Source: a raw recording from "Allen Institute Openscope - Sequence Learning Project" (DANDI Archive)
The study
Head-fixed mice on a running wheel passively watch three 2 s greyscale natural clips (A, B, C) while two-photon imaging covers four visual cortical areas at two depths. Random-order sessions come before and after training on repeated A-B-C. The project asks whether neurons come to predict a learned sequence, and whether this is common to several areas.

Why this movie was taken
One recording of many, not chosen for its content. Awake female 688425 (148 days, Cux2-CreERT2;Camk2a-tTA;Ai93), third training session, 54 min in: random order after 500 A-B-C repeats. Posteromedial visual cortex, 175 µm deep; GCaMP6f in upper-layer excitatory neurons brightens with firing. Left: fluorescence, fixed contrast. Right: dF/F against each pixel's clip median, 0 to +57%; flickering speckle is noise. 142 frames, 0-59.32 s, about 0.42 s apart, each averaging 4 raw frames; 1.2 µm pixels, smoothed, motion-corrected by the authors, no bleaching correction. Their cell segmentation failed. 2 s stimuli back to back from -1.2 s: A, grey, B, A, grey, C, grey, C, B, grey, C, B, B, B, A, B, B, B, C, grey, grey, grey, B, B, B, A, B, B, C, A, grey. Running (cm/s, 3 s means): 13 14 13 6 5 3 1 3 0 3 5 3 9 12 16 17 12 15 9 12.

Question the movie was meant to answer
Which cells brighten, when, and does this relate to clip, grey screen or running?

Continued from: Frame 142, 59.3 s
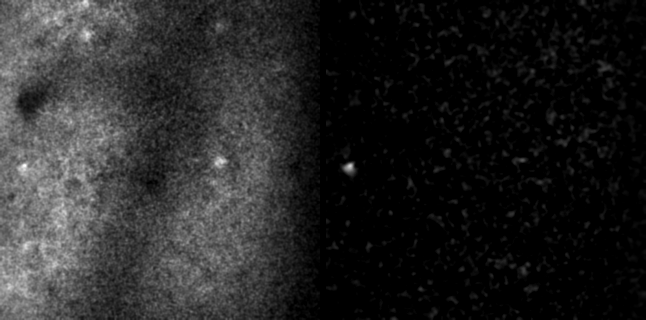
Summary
Layer 2/3 pyramidal neurons fired sparsely: a few cells at a time brightened as spikes let in calcium, then faded as pumps cleared it. Each clip set off a relay in which particular cells fired at particular moments. In B, edge cells led at 0.6–1.2 s, others followed at about 1.4 s and inner cells at 1.6–1.9 s (3.8–4.6, 32.0–32.4, 33.7–34.5, 43.8–44.6, 45.4–46.7, 51.7–52.6, 53.4–54.7 s). In the Bs from 14.8 to 26.8 s a different pair dominated instead, one of which fired again at 29.9 s. C recruited an early set (9.3, 13.0–13.5, 19.4 s) and late cells (14.3, 20.6, 36.2, 56.0–56.8 s). A was quiet at first, but two cells fired 1.3–2.1 s into every A (0.4, 6.3–6.7, 28.2–28.6, 50.5, 58.5–58.9 s). Grey was sparse, not silent (11.8, 17.2–18.5, 39.5 s). Diffuse neuropil was highest late in B and lowest late in grey. No shift of the imaged plane was evident, though small axial movements cannot be excluded.

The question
Largely yes for clip: activity is best explained by which clip is on and the moment within it. The late-A cells fired in 5 of 5 As and in no other stimulus window; the late-B cells recurred in most Bs outside the 14.8–26.8 s block. Response size varied far more than timing, as reported for natural clips in mouse V1 (PMC8397750). Preferences persisted at matched positions in two other sessions of this mouse: one pair cell fired about 1 s into all 11 Bs, and a late-C cell in 11 of 15 Cs and nothing else. One of those sessions preceded training, so training did not create this tuning. A few cells recurred in grey, but none in every grey. Running does not explain the subsecond order, which held from 3 to 17 cm/s; slower modulation remains open, and in other work running and activity are on average negatively related in this area (PMC8967903). Learned prediction is unresolved: A-to-B and B-to-C each occur only twice.

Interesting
1. The same clip used two partly different sets of cells. The pair ruled the Bs from 14.8 to 26.8 s, during slow running; the other set ruled the first B and most after 30.8 s, including Bs at 3–5 cm/s. In the session two days earlier the pair cell fired in all seven Bs at 4–30 cm/s, so neither running nor a preceding C is required. Gaze, arousal or adaptation could choose the set. High confidence in the switch, low in its cause. Test with eye and pupil tracking.

2. Two early-C cells, on the far side and beside the band, were strong in the three Cs after grey and weak or silent in the two after B, the trained order. Expectation, adaptation or a need for the grey-to-C change could explain it. The one beside the band did answer C after B two days earlier, which argues against fixed suppression. Low confidence; test with many B-C, A-C, C-C and grey-C transitions before and after training.

3. Neuropil rose late in B and sank in grey at both slow (17.2–18.5 s) and rising (37.9 s) running, so visual drive to dendrites and axons probably matters more than locomotion. Blood absorption can mimic such signals, but in V1 gratings lowered a calcium-insensitive label (PMC12119086), opposite to the rise here. Moderate confidence; test with a calcium-independent label in this area.

4. One central cell stayed bright throughout with little dF/F change. It could have high indicator expression, high resting calcium or poor health. Test with z-stacks to check nuclear filling.

